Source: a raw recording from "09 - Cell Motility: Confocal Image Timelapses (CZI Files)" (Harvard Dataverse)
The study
Live cells in hydrogels (3D culture inferred) were imaged hourly in four sessions under three conditions: Control, Stiff and CondMed (inferred: untreated, gel stiffening, conditioned medium). Each had three gels, three fields per gel. Species, cell type and gel composition are not stated.

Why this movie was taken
It is one of many fields collected for cell tracking; this is Control, gel 2, field 2, last session. Left, grey: constitutive red fluorescent reporter, maximum projection of 27 confocal planes (nominal step 5.67 µm), so depth is lost. Right: the same signal in red over brightfield (grey, middle plane only), used by the authors to track gel drift. Ten frames, 1 h apart, labelled hours 65-74 (file clocks suggest up to 1 h earlier); what hour 0 marks is unknown. Each panel is 639 µm wide, 1.07 µm per pixel. Drift in xy and focus is uncorrected: motion shared by the whole field is gel or stage drift, and cells can brighten or fade by changing depth. The brightest parts saturate. Brightfield also shows objects outside the imaged depth, so lack of red does not mean lack of reporter. Large round outlines in brightfield are unidentified.

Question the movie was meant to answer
Do cells in a control hydrogel move or change shape over 9 h, once shared drift is discounted, and how?

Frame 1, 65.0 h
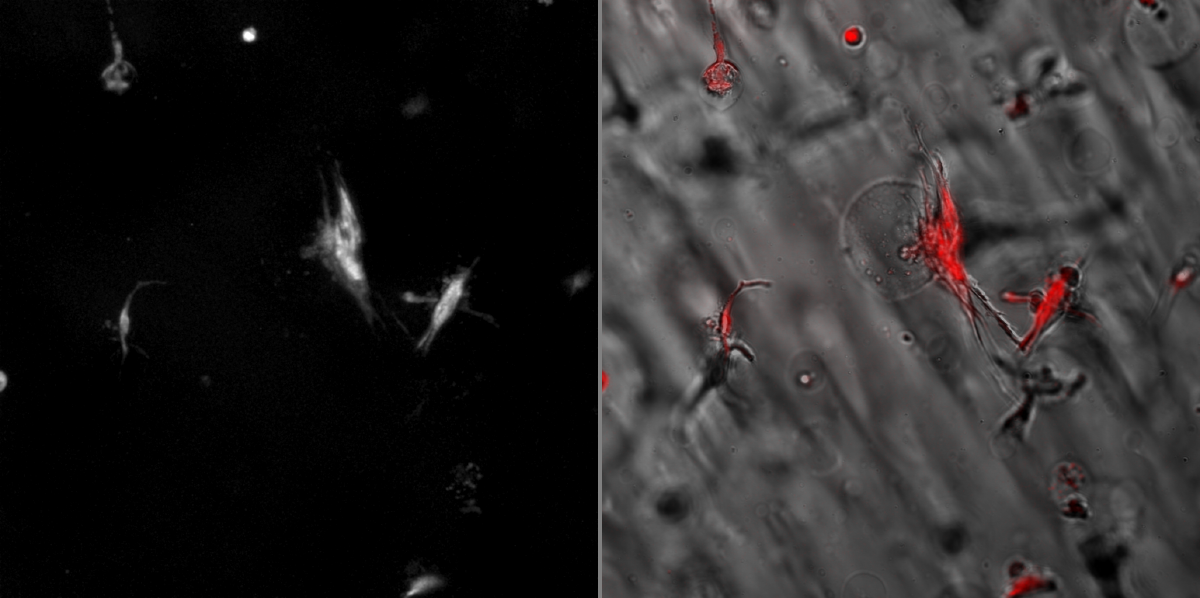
These cells are living inside a hydrogel, and the question is whether they move through it or reshape within it. In other 3D matrices, elongated mesenchymal-type cells push out actin-based protrusions, grip the matrix through integrins and pull with actomyosin. To advance, they must also squeeze through, degrade or displace the network, so protrusions can come and go while the body stays put. The constitutive reporter outlines cell shape but does not measure motility or signalling.

By 65 h several cells are already well spread. The largest central structure, a spindle nearly 200 µm long, frays into fine processes at both ends and could be one cell or several overlapping ones. Its neighbour is a shorter spindle with side branches, one ending in a bulb, so it is probably probing or anchored in several directions. Brightfield shows thin processes from the large spindle reaching toward the neighbour's lower tip; the projection cannot prove contact. A slender cell to their left has a curved process, while another near the upper edge has a rounded body on a single long stalk.

Not all cells are spread: one is compact and round, and a speckled, fragmented body at lower right may be dying. One frame cannot show which protrusions are extending or retracting, or whether any cell is migrating.

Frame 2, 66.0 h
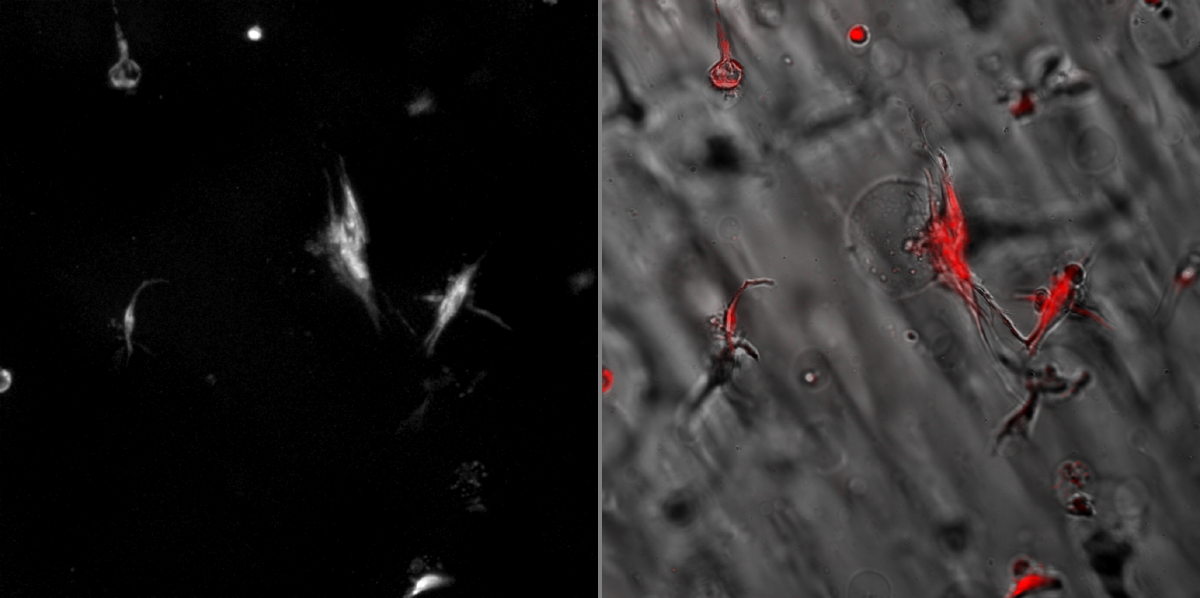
Discounting a small drift shared by the whole field, the cells stay in place while one of them trades reach between its arms. The branched neighbour of the large spindle has lengthened its outer side branch by roughly 10-15 µm, while the opposite branch has pulled in by a similar or slightly larger amount and lost the bulb at its tip. Its lower end ends in two prongs, and the one pointing away from the large spindle has gained a few micrometres. The body stays put, so the cell is exploring the gel rather than migrating. Probably actin polymerisation drives one arm outward while adhesions on the other release and contraction draws it back, although an arm tilting out of the imaged depth could also look shorter.

The large spindle and the slender cell hold their form, the latter keeping its bent process, which suggests stable anchorage. The stalked cell's reporter now outlines a clearer rim, perhaps through cortical rounding or a shift in depth.

Below the neighbour, a branched cell that was barely detectable in the reporter brightens about threefold. The large spindle, its neighbour and the compact round cell hardly change in brightness, so this cell has most likely come further into the imaged depth.

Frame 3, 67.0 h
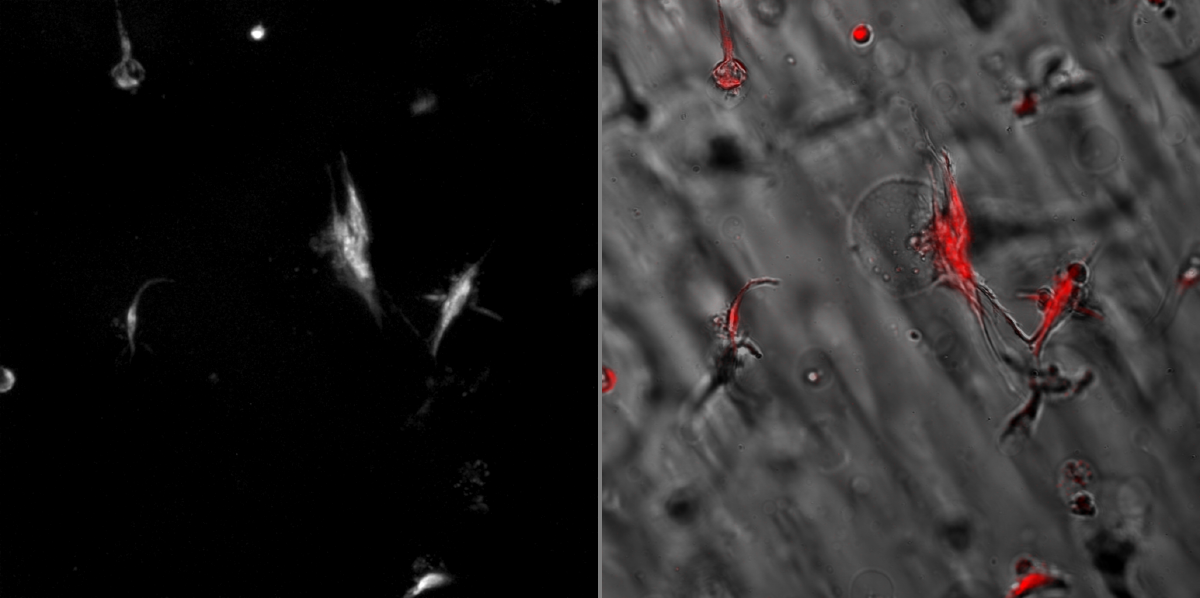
The branched neighbour of the large spindle now gives back its outer arm. After the few micrometres of drift shared by the field are discounted, the tip sits about 15 µm closer to the body than an hour ago, cancelling the earlier lengthening. The body has not followed, so the arm looks like a probe that failed to hold. Probably its tip never built adhesions strong enough to resist actomyosin contraction, and the cell drew it back, although tilting in depth could also shorten it in projection. At the neighbour's lower end the prong facing the large spindle fades while the other gains a few micrometres, so reach shifts there too.

The large spindle keeps its body and main prong, but its finest upper process loses the forked end and about 10 µm of its visible length in brightfield. It is probably starting to let go at that tip, though a tilt out of the brightfield plane could look the same.

The slender cell stays put, and the kink in its process softens slightly with almost no change in reach, which fits a small shift in tension or gel contact rather than growth.

The branched cell below fades by about two fifths while its brightfield outline remains. Other weak structures fade to a similar degree, so this is mostly poorer detection and says little about depth or the cell itself.

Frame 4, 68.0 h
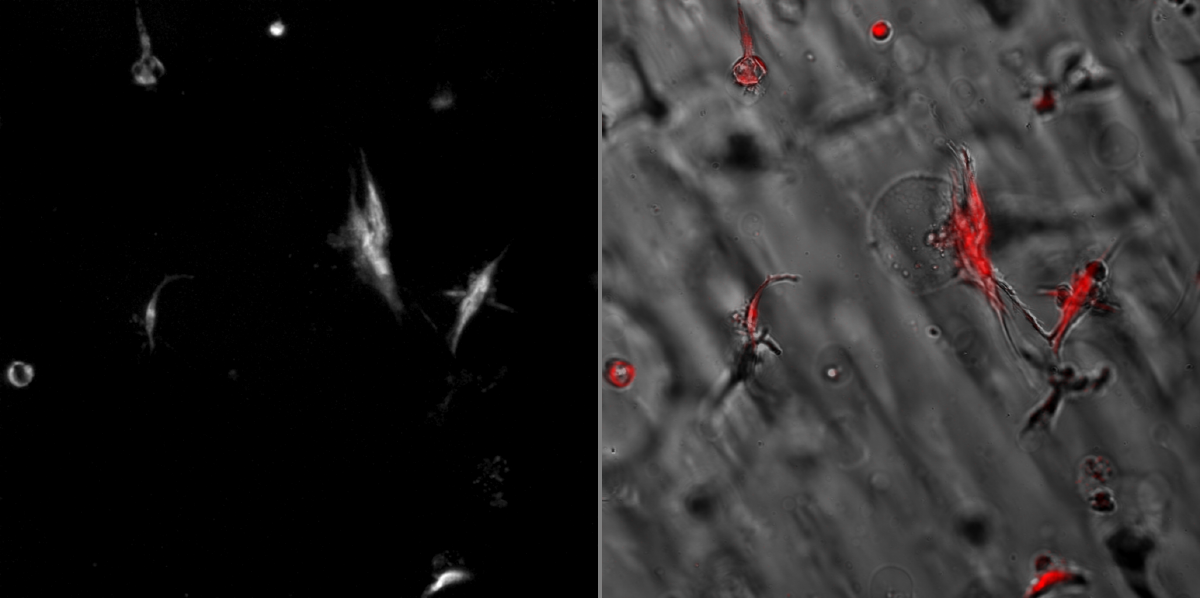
The cells hold their ground while two of them give up reach and a third starts a new branch. The whole field has drifted about 20 µm together, and once that is discounted no body has migrated. The large spindle's fine upper process shortens by roughly another 15 µm and now ends in a hooked tip much nearer the body. Probably its far adhesions let go and contraction drew the process back. A small tilt out of the brightfield plane could look similar, although neighbouring structures stay sharp. A faint trace lies farther out, but it was already there beside the longer process in earlier hours, so it need not be a remnant of this withdrawal. The main body stays put, so the spindle's other anchors still hold.

The branched neighbour draws its outer arm in by about another 10 µm in the reporter, although brightfield shows less change. This continues the withdrawal of the hour before.

At the base of the slender cell, the side branch seen in brightfield forks: a short new prong points toward the cell body while the old limb keeps its length. Probably actin has begun to push out at a second site on the branch. The cell's long process sharpens its kink again at unchanged reach.

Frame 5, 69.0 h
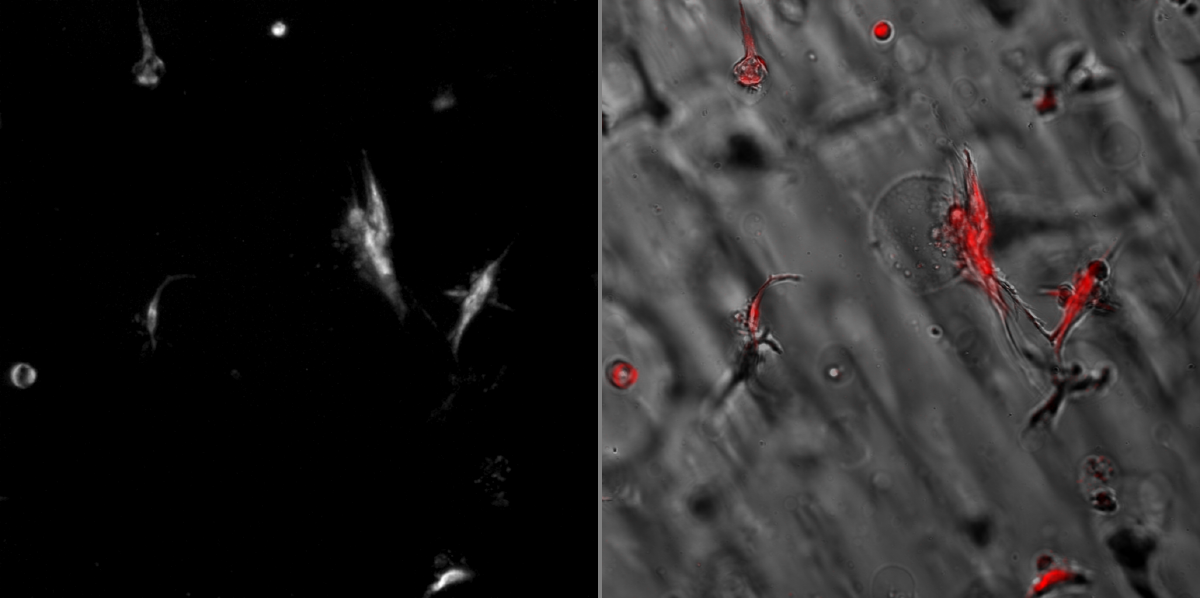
The large spindle is now drawing in a second part of its upper end. At 68 h its left-hand prong was a tapered arm filled with reporter. Now a rounded bulb about 15-20 µm across sits at the prong's base, brighter than that region was an hour ago although the other cells are slightly dimmer, and only thin, faint strands continue over the outer 30 µm or so. Probably adhesions along the prong weakened and actomyosin contraction pulled cytoplasm back, leaving strands that resemble retraction fibres. A large bleb, or an overlapping second cell rounding up, could also produce the bulb. The main prong keeps its reach and the body stays put once the slight shared drift is discounted, so this is local remodelling rather than migration.

The spindle's fine upper process stays short, with no sign of regrowth after its withdrawal.

The slender cell keeps its kinked process, and its side branch holds both limbs of the new fork. The branched neighbour keeps its outer arm short and changes little.

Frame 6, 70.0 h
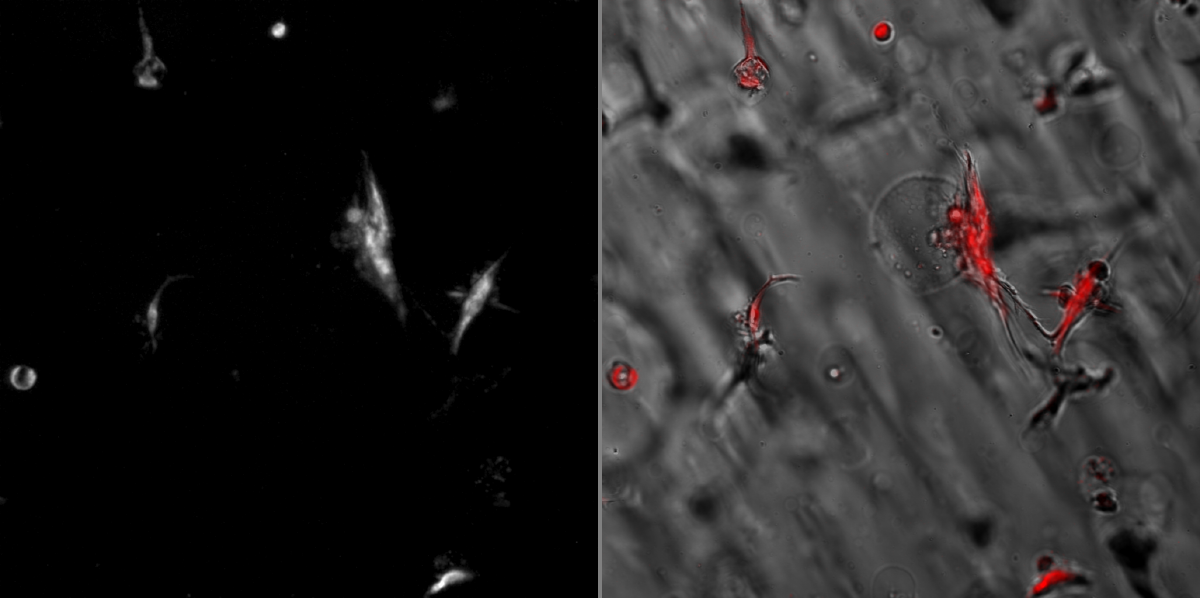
The slender cell gives up the older limb of its forked side branch while its long process stays anchored. In brightfield the branch was about 30 µm long at 69 h. Its outer part is now gone, leaving the newer prong as a thick stub pointing toward the cell body and a small dark dot where the old tip had been. Probably actomyosin contraction drew the old limb in after most of its adhesions let go, and its cytoplasm may be feeding the surviving prong. The dot may be a torn-off bit of membrane or tip cytoplasm still held by the gel. The branch carries little reporter, so it may belong to an overlapping cell, and tilting could mimic shortening.

The large spindle's bulb is rounder and more sharply set off, and the strands above it have faded in both reporter and brightfield, so the prong has not regrown. That fits continued withdrawal, though a large bleb or an overlapping second cell remains possible.

The branched neighbour holds its outer arm at about the same length. Bodies stay in place after small shared drift.

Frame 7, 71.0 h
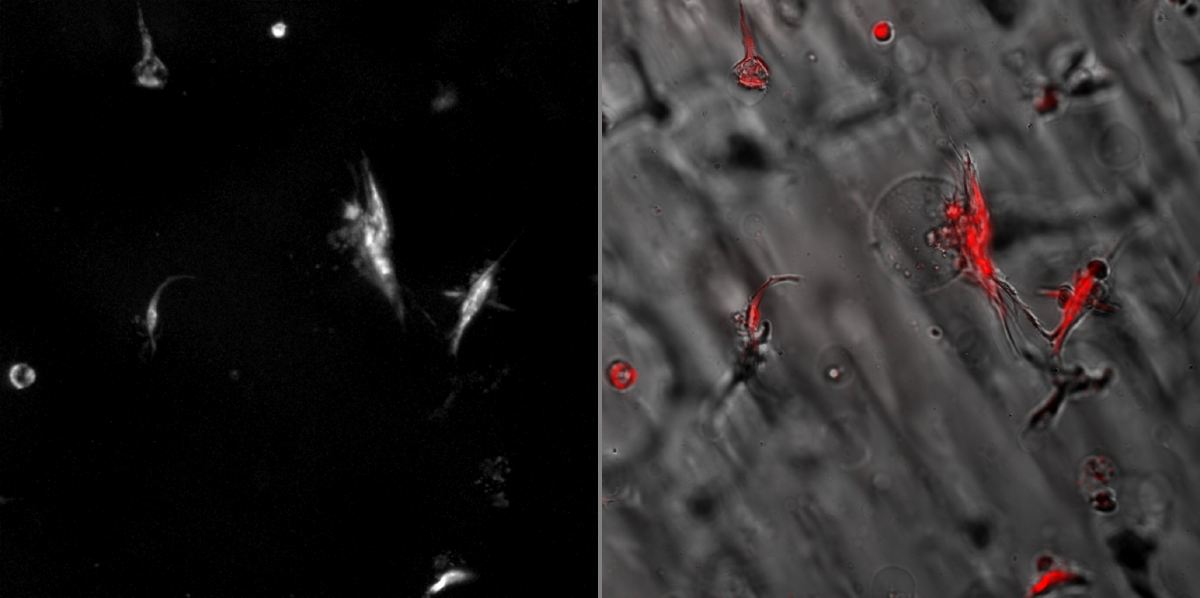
The slender cell redirects its side branch. The stub left at 70 h has grown by roughly 10 µm into a curved finger running up alongside the cell body, while the dot at the old tip stays where it was. Within three hours the branch has forked, lost its old limb and extended the new one, so the earlier loss was a change of direction rather than a simple retreat. Probably actin polymerisation now favours the new prong, although the branch has little reporter and could belong to an overlapping cell.

The large spindle keeps reworking its withdrawn prong without moving its body. At 70 h the bulb at the prong's base was nearly round. Now it is angular, with short points, one aimed along the old prong. An inert rounded remnant would be less likely to change this way, so probably its cortex is being pulled or is pushing out small protrusions. Faint strands are visible above it again. Brighter signal across the whole field helps reveal them, but brightfield shows them too, so they have either re-extended thinly or swung back into view. No arm has formed. Beside the bulb, small rounded lobes stand out more distinctly, perhaps blebs from local contractility.

The branched neighbour's outer arm stays short, and its opposite arm reaches about 5 µm farther. Bodies remain in place.

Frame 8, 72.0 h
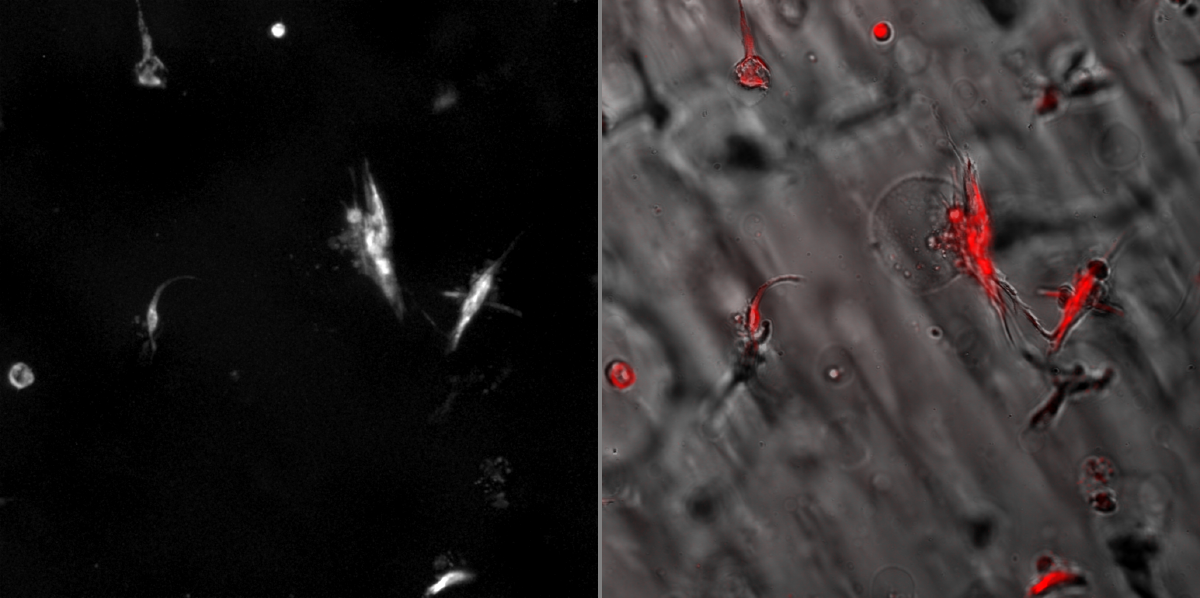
The branched neighbour may be probing again with its outer arm. After the slight shared drift is discounted, the reporter reaches about 5-10 µm farther from the body than at 71 h and runs more evenly to a blunt end. Brightfield shows only a few micrometres of change and all cells are brighter this hour, so the lengthening is small and partly better detection. Probably actin polymerisation is starting to drive the arm out again. The body has not followed, so this remains exploration rather than migration.

The cell's lower end has swung several micrometres and curves toward its junction with the thin process from the large spindle. That could reflect tension between linked cells or through the gel, but contact is unproven.

The large spindle gives up reach at its main upper prong: in brightfield its tip lies about 9 µm closer to the body than at 69 h after a gradual withdrawal, and the reporter has shortened although the image is brighter. A faint dot remains near the former tip. The finer process beside it is instead several micrometres longer than at 70 h, so one end of the cell is retracting and extending at once. The bulb is rounder again, and thin strands above it reach nearly to the old prong's tip without forming an arm.

The slender cell's process has lost its sharp kink and now runs as a smooth arc at unchanged reach, as if a contact or tension point along it had let go.

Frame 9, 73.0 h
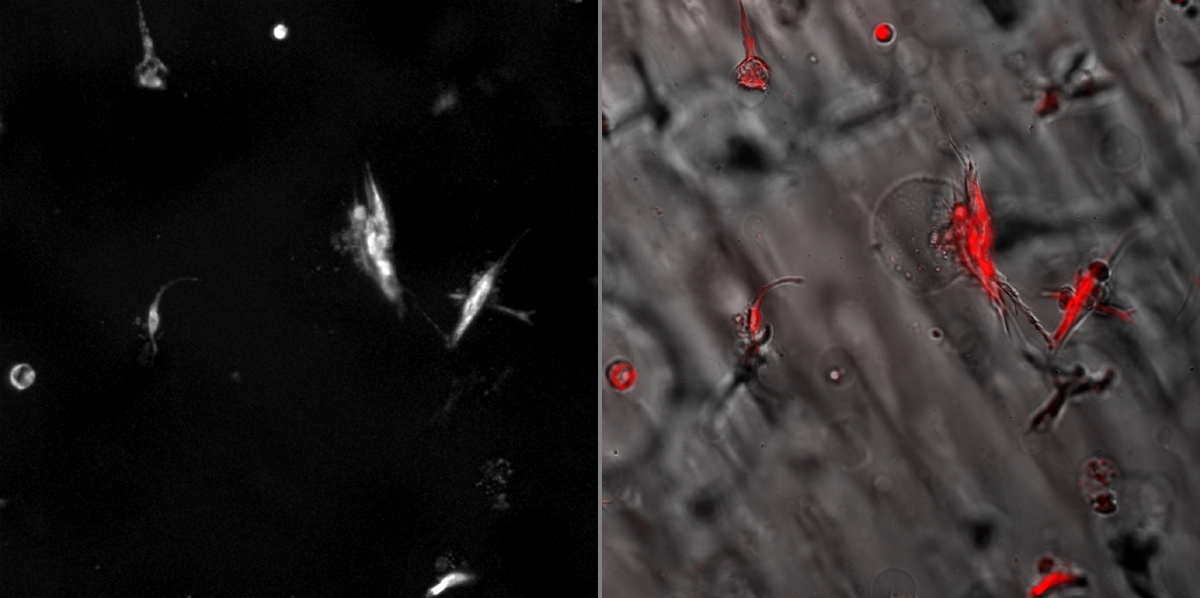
The branched neighbour's outer arm advances and its tip now splits. After the slight shared drift is discounted, the arm gains another 10-15 µm, and its blunt end has become a fork with two short prongs. Both reporter and brightfield show the longer arm and new tip shape, so active growth is likelier than tilting. Probably actin is polymerising at two sites, perhaps where the tip met resistance or two gaps in the gel.

The opposite arm shortens by about 5-7 µm, while the prong at the cell's lower end that pointed away from the large spindle draws back, about 10 µm since 71 h. The body has not advanced, so reach is being redistributed rather than the cell migrating. With that prong gone, the lower end comes to a point where it meets the large spindle's thin process, and reporter marks the process as a nearly continuous line to it. The process already ran there in brightfield and all cells are brighter than two hours ago, so the line is partly better detection. The neighbour's convergence on that point favours an anchor or link there, though projection cannot prove contact.

The spindle's bulb becomes less regular and the strands above it fade, so the old prong is not regrowing as an arm. The main upper prong shortens slightly further. The stalked cell keeps its shape and its stalk.

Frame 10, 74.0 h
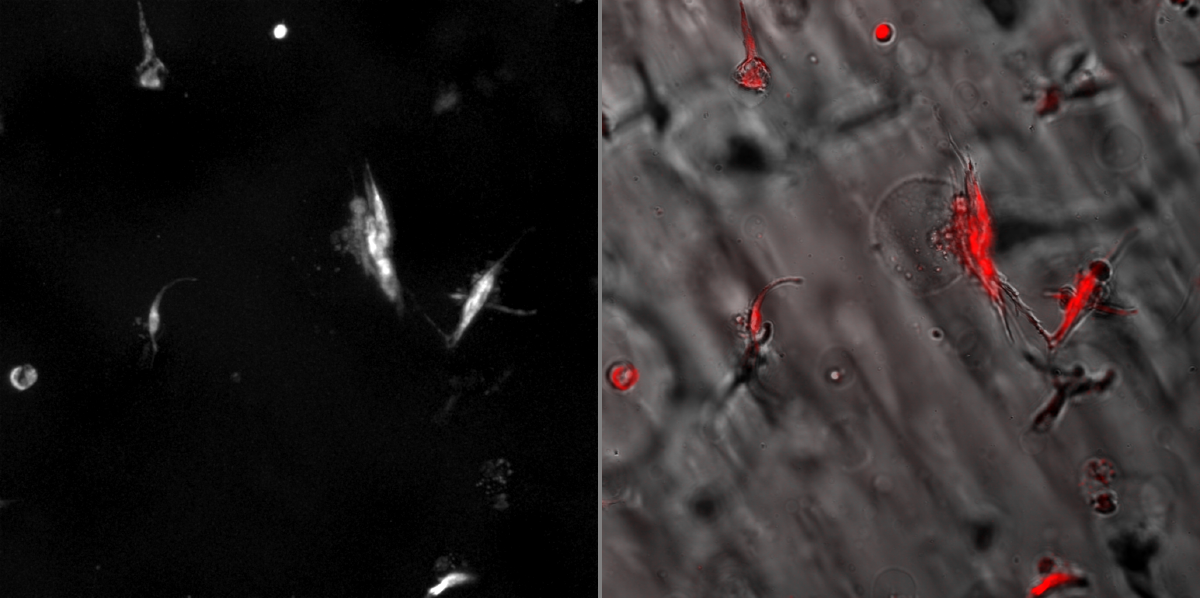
The branched neighbour of the large spindle resolves its forked arm into a single process. The lower prong disappears in both the reporter and brightfield, while the upper one stays, and the arm straightens toward it with almost no change in reach. The cell probably tested two paths, kept the better-anchored prong and drew the other back by contraction. The lost prong could instead have merged into the arm or tilted in depth.

The cell's lower end stays beside the large spindle's thin process after drawing back last hour, consistent with a shared anchor or link, though contact remains unproven.

The large spindle's bulb rounds up again, dims and shifts several micrometres outward along the old prong, so its cytoplasm is still mobile, but no arm has regrown. The slender cell keeps its bent process.

Over these nine hours, the tracked bodies show no clear migration beyond shared drift. Some cells reshape by extending, withdrawing and flexing protrusions around anchored bodies.

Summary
Elongated cells in this gel keep their bodies anchored while their protrusions extend, withdraw and bend. Dermal fibroblasts in degradable synthetic gels can move by elongating, attaching, translocating the body and releasing the rear (PMC3857815); here protrusions change without body translocation. Actin polymerisation, adhesion and contraction are inferred. The large spindle's fine upper process lost roughly 25 µm from 66 to 68 h and regained about 10 µm from 70 to 73 h. Its left prong gave way to a basal bulb at 69 h and never regrew as an arm, though thin strands came and went above it. Its main upper prong shortened by about 10 µm from 69 to 73 h. The branched neighbour extended its outer arm at 66 h as the opposite arm pulled in, withdrew it at 67-68 h, extended it again mainly at 73 h with a forked tip, and kept one prong at 74 h. The slender cell's side branch forked at 68 h, lost its old limb at 70 h and grew the new one at 71 h, while its long process changed from kinked to a smooth arc by 72 h. Compact cells stayed unspread. The field's shared drift, including about 20 µm between 67 and 68 h, was not migration.

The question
The movie answers this partly. Some cells changed shape, but no tracked body clearly migrated: after shared drift is discounted, body positions shift by only a few micrometres over nine hours. Reshaping is best supported where it is plain in brightfield or in both channels: the neighbour's arm at 73-74 h and the slender cell's branch at 68-71 h. The spindle's losses are probable retractions, less secure because focus or tilt could contribute. Reporter brightness fell until 70 h and rose afterwards across this field and in two other control fields, so fading or brightening of faint processes is weak evidence by itself. The neighbour's upper process became traceable farther out, but that could be detection or focus. Movement in depth and movements reversed within an hour could be missed. One control field cannot show how stiffness or conditioned medium changes this behaviour.

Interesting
1. A thin process from the large spindle meets, in projection, the neighbour's lower end from the start. The neighbour's other lower prong grew beside this point, then withdrew by 73 h, leaving the end converging on it. It could be an adhesive or tension-bearing link. Confidence is low to moderate, since the two may only overlap. High-resolution z-stacks with membrane and cadherin labels would test contact, and laser cutting would test tension through recoil.

2. The spindle's bulb changes between round and angular from 69 to 74 h. This could reflect blebbing or contraction of a withdrawn prong, or a separate cell. The shape changes are fairly secure, the cause is not. Minute-scale imaging with actin and nuclear markers, with and without myosin inhibition, would separate these.

3. The slender cell's branch left a small dot at its old tip that stayed in place from 70 to 74 h, and a similar dot remained near the spindle's withdrawn main tip. Retracted protrusions are known to leave retraction fibres that can carry vesicles (PMC11081009), so these may be membrane left on the gel, or only debris. The dot's persistence is secure, its identity is not. Membrane and tetraspanin labels would distinguish them.

